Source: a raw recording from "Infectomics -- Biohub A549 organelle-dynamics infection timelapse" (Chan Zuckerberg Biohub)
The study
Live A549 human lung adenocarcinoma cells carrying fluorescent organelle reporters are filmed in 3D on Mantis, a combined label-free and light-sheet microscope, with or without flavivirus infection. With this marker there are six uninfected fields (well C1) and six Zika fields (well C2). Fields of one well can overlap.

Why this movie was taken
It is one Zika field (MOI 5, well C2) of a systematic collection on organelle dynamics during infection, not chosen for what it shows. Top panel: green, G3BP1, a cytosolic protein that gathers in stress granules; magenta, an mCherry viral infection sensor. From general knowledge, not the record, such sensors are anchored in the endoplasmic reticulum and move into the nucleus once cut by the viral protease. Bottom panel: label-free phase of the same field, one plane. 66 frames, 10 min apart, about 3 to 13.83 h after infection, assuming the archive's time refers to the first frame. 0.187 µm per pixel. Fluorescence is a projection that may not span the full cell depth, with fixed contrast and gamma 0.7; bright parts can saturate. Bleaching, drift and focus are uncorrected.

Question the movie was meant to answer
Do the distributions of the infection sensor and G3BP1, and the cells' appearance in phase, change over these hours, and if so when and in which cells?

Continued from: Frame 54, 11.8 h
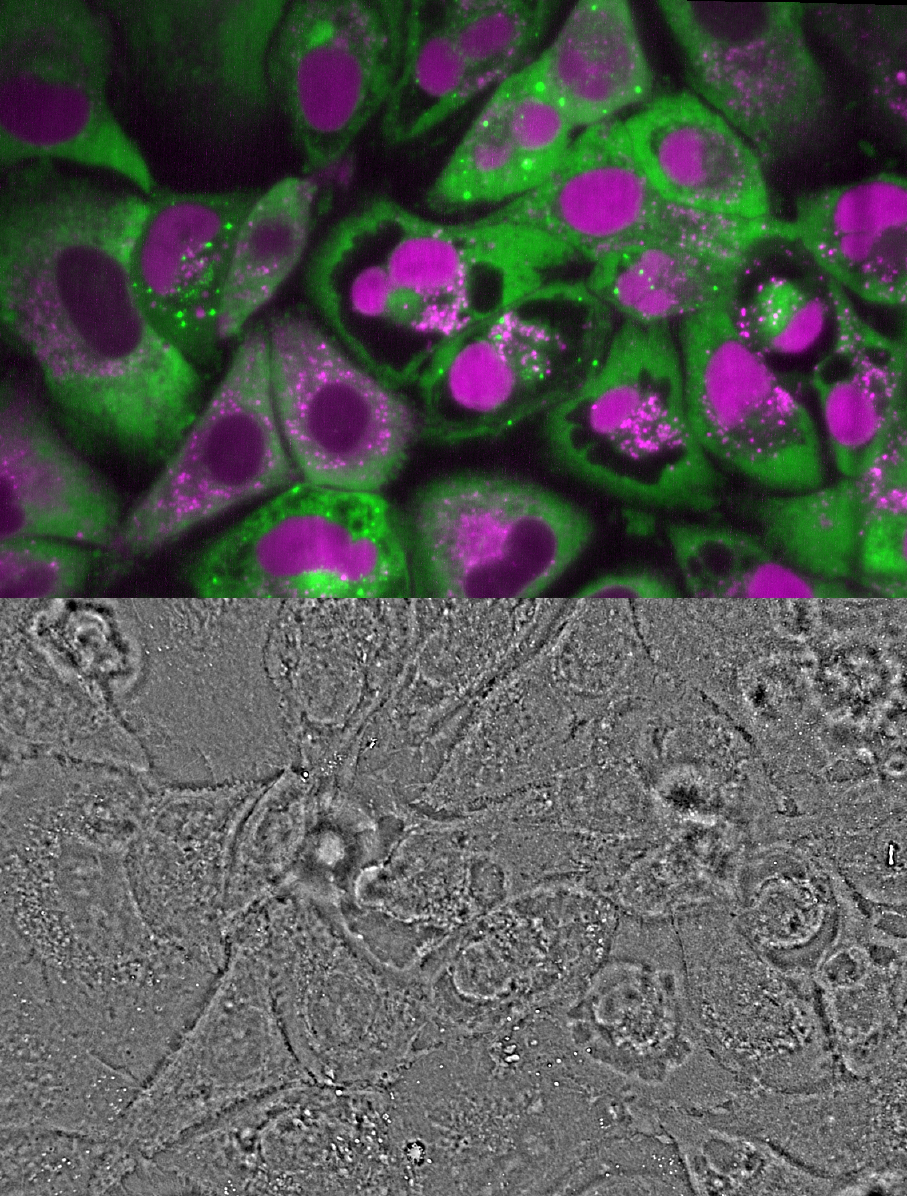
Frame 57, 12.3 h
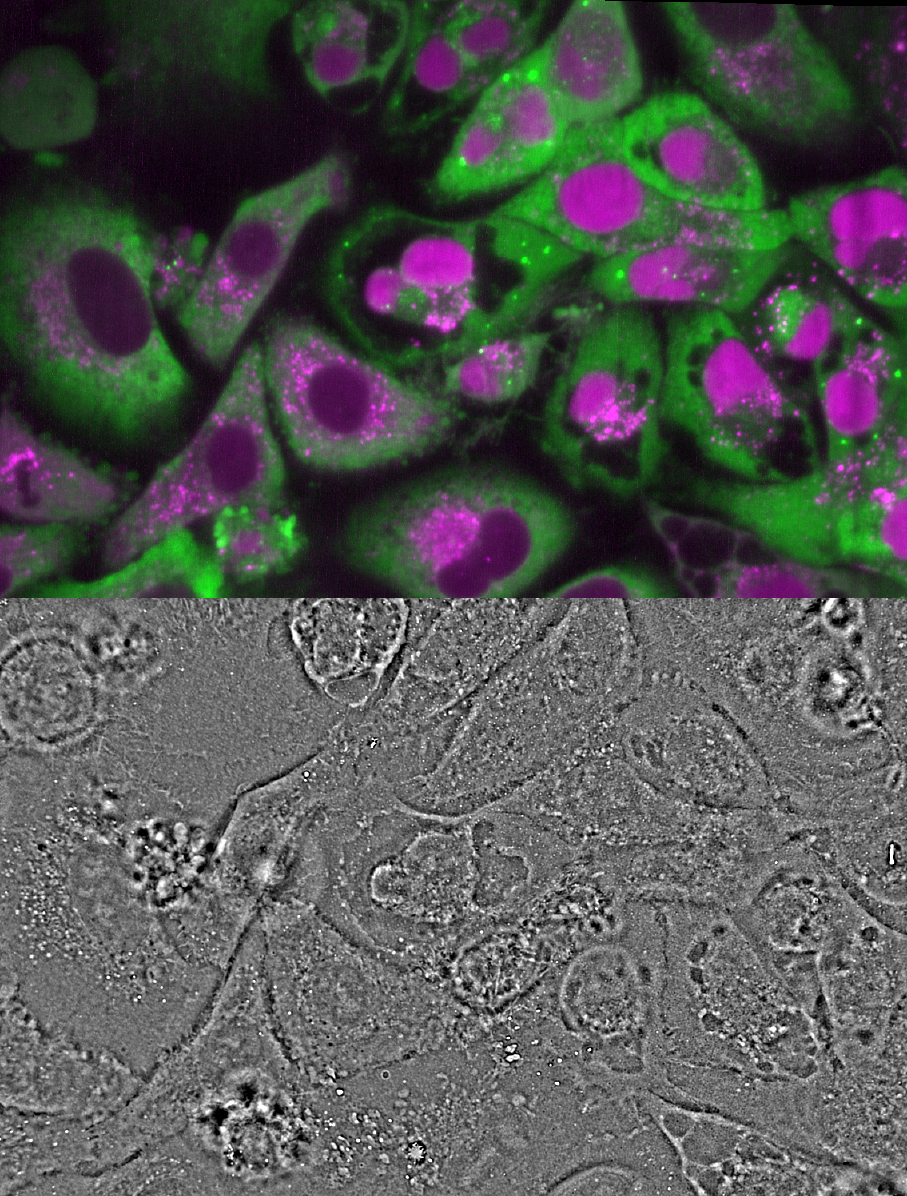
Death now overtakes several sensor-positive cells within half an hour, by more than one route. The oval vacuolated cell contracts by 12.0 h into a refractile ball, losing its large crescent and thin G3BP1 rim, then shrinks and dims, leaving thin strands behind. Its vacuole probably emptied or collapsed as adhesions failed. The holed, G3BP1-bright cell at the bottom also fragments into bubbly blebs by 12.0 h. The left granule-bearing cell, whose vacuole had closed about two hours earlier, stays flat until 12.0 h, blebs by 12.2 h and breaks up by 12.3 h; standing vacuoles are therefore not needed at the moment of death, and its fragmentation resembles apoptosis.

Vacuolation spreads in some cells and recedes in others. The elongated cell near the right edge opens peripheral spaces from 12.0 h, and a cell at the bottom edge is filled with large, thin-walled vacuoles. The bright-puncta cell's moat instead shrinks from 12.0 h to a remnant by 12.3 h. An upper cell contracts between 12.2 and 12.3 h with large clear spaces around its nucleus.

Sensor-dark cells remain intact. At the left edge, another sensor-low cell shows a dark central bar flanked by puncta, possibly mitosis. The pale upper-left cell shows a dark bar at 12.2 h before becoming a sphere, so it too is probably mitotic.

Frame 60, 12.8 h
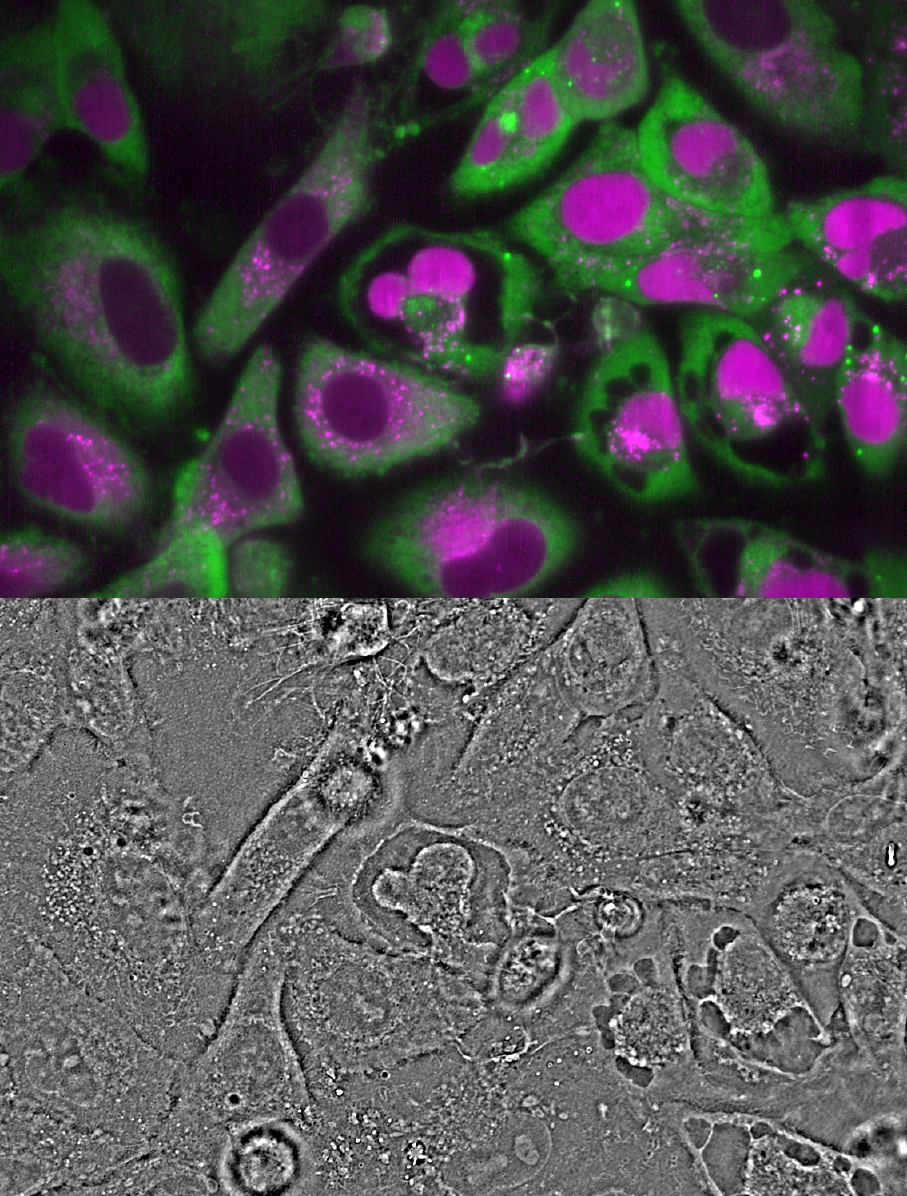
Vacuoles enlarge and join while other cells keep dividing, including one with rising sensor. In the paired-nucleus cell, patchy spaces become a nearly continuous moat by 12.7 h, pressing G3BP1 into a thin rim while the nuclei and their central G3BP1-rich zone stay together. The elongated right-hand cell gains one large crescent, and its left neighbour sharp, rounded spaces, consistent with fusion of swollen ER.

The contracting upper cell loses its vacuoles and rounds up by 12.5 h, later showing retraction fibres, so collapse again follows vacuolation. The lower-right G3BP1-bright cell withdraws abruptly between 12.7 and 12.8 h, probably dying. At the bottom, the blebbing body becomes a smooth, pale sphere, probably swelling as its membrane fails (secondary necrosis).

The pale upper-left sphere was mitotic: two cells spread from it by 12.5 h, with nuclei evident by 12.7 h. The mother's nuclear sensor had risen about fourfold since 5.5 h, so partial cleavage did not block division. The left-edge cell re-forms a lobed nucleus, supporting mitotic exit, although its sister is not certain. The slender sensor-low cell extends toward the space left by the collapsed upper cell.

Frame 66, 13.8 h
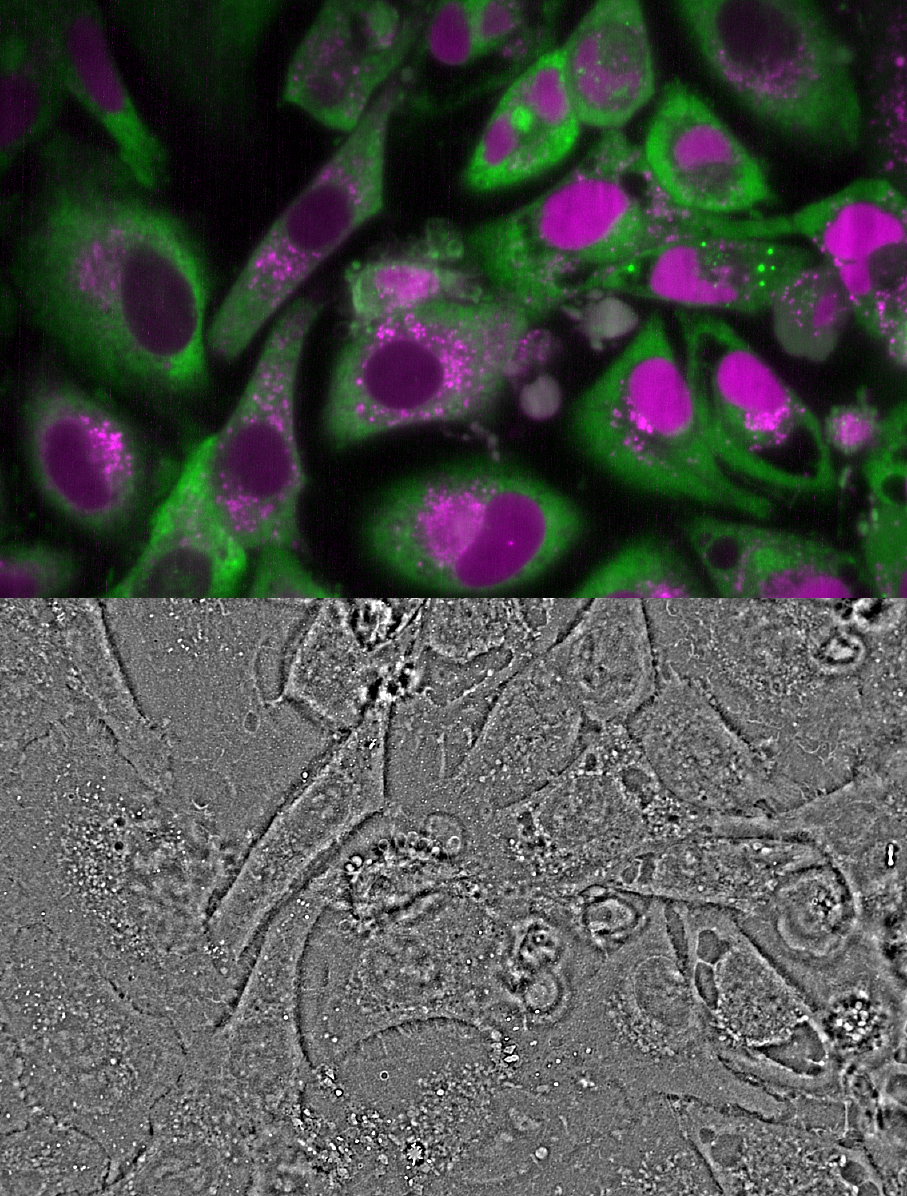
Sensor-positive cells keep dying, and losing vacuoles does not guarantee survival. The paired-nucleus cell holds its moat until 13.0 h, then collapses by 13.2 h into a blebbing body, pulling its thin G3BP1 rim inward; fragments remain beside an intact sensor-dark cell. A right-edge cell also collapses by 13.2 h. The bright-puncta cell above it, whose moat had already closed, takes another route between 13.7 and 13.8 h: it balloons and pales, its nucleus shrinks and its G3BP1 specks vanish, suggesting membrane failure and lysis.

By contrast, the cell with sharp, rounded spaces loses them by 13.3 h and spreads with diffuse G3BP1, its nuclear sensor still strong. Its swollen compartments probably drained or were reabsorbed, without proving lasting recovery. Its neighbour keeps a smaller crescent.

The central lobed-nucleus cell, which lost its own vacuoles hours ago, gains brighter G3BP1 granules as clear spaces appear nearby, so it survives under continuing stress. The rounded body that had sat above the slender cell since about 5.7 h slips beside it at 13.3 h, attaches and spreads from 13.5 h, and shows sensor puncta, so prolonged rounding need not mean death. Sensor-dark cells stay unvacuolated, supporting infection as the driver.

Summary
Zika-exposed A549 cells first migrate and divide normally, then diverge. From 3 to about 5.5 h, sensor stays mainly in perinuclear puncta and G3BP1 is diffuse. Nuclear sensor then rises cell by cell, from about 5.7 h in the earliest cells and 7.2–7.8 h in others, while some stay flat to the end, consistent with NS2B-NS3 cleavage as viral polyprotein is made at the ER. A minority form stress granules, first at 6.8 h and about an hour after nuclear sensor began to climb in that cell, probably as translation initiation stalls. That cell collapses by 9.5 h without new vacuoles, while another loses its granules by 9.5 h without collapsing.

Beginning at about 9.0 h and spreading from 9.8 h, sensor-positive cells open perinuclear vacuoles, probably swollen ER as reported for Zika (PMC6971992), that join into crescents or moats. Many then collapse, bleb or lyse, especially after 12 h. Several cells lose their vacuoles while still flat, and some of these die later. Sensor-dark cells stay unvacuolated. Divisions continue to about 12.5 h, including in cells whose nuclear sensor has risen, so damage follows infection state cell by cell.

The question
The movie answers largely yes, cell by cell. Sensor distribution changes clearly: nuclei are dim at 3.0–5.5 h, many are brighter by 7.5 h, and bright nuclei beside dark ones persist at 10.5–13.8 h. Field-wide brightness steps at 5.3, 8.3 and 13.5 h also occur in uninfected fields and must be discounted, but the selective rise remains. G3BP1 changes only in some cells: granules from 6.8 h, juxtanuclear patches from about 8.7 h, and exclusion from vacuoles. In phase, vacuoles appear from about 9.0 h, with refractile or swollen dying cells from 9.5 h. The two uninfected fields compared show no sustained nuclear rise, granule response or vacuolation, which with sensor-dark neighbours supports infection as the cause; a viral stain is still needed. Uninfected cells divide in equally few frames, so quick mitosis is not viral and the frame interval may be understated. If so, all onsets here are later than labelled; a similar reporter entered nuclei from about 8 h in dengue infection (PMC9640912).

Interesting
1. Round G3BP1-rich zones form beside indented nuclei in sensor-positive cells from about 8.7 h; one vanishes by 11.5 h. G3BP1 co-localizes with double-stranded RNA in Zika-infected Huh7 cells (PMC6613768), so these may be viral replication zones, or simply organelle-poor cytoplasm. The pattern is fairly certain, its identity is not. Staining for double-stranded RNA, NS3 and ER, with a free fluorescent protein as volume control, would test this.

2. Vacuolation can reverse: at least four sensor-positive cells lose their vacuoles, by about 10.2, 10.7, 12.3 and 13.3 h. One of them fragments two hours later, one lyses at 13.8 h, and one survives more than three hours with granules. Swollen ER may drain or be reabsorbed. Disappearance is fairly certain, recovery is not. Longer imaging with an ER-lumen marker and a membrane-integrity dye would show which such cells survive.

3. Lobed nuclei re-form after division, and one binucleate cell gives daughters with one lobed nucleus each (4.7–5.5 h). Lobed and paired nuclei are also common in uninfected fields, so this is a trait of the line. Nuclei may re-form around the centrosome and its organelles, or chromosome sets may fuse incompletely. The shapes are clear, the cause is a guess; chromatin, lamin and centrosome imaging would separate these.

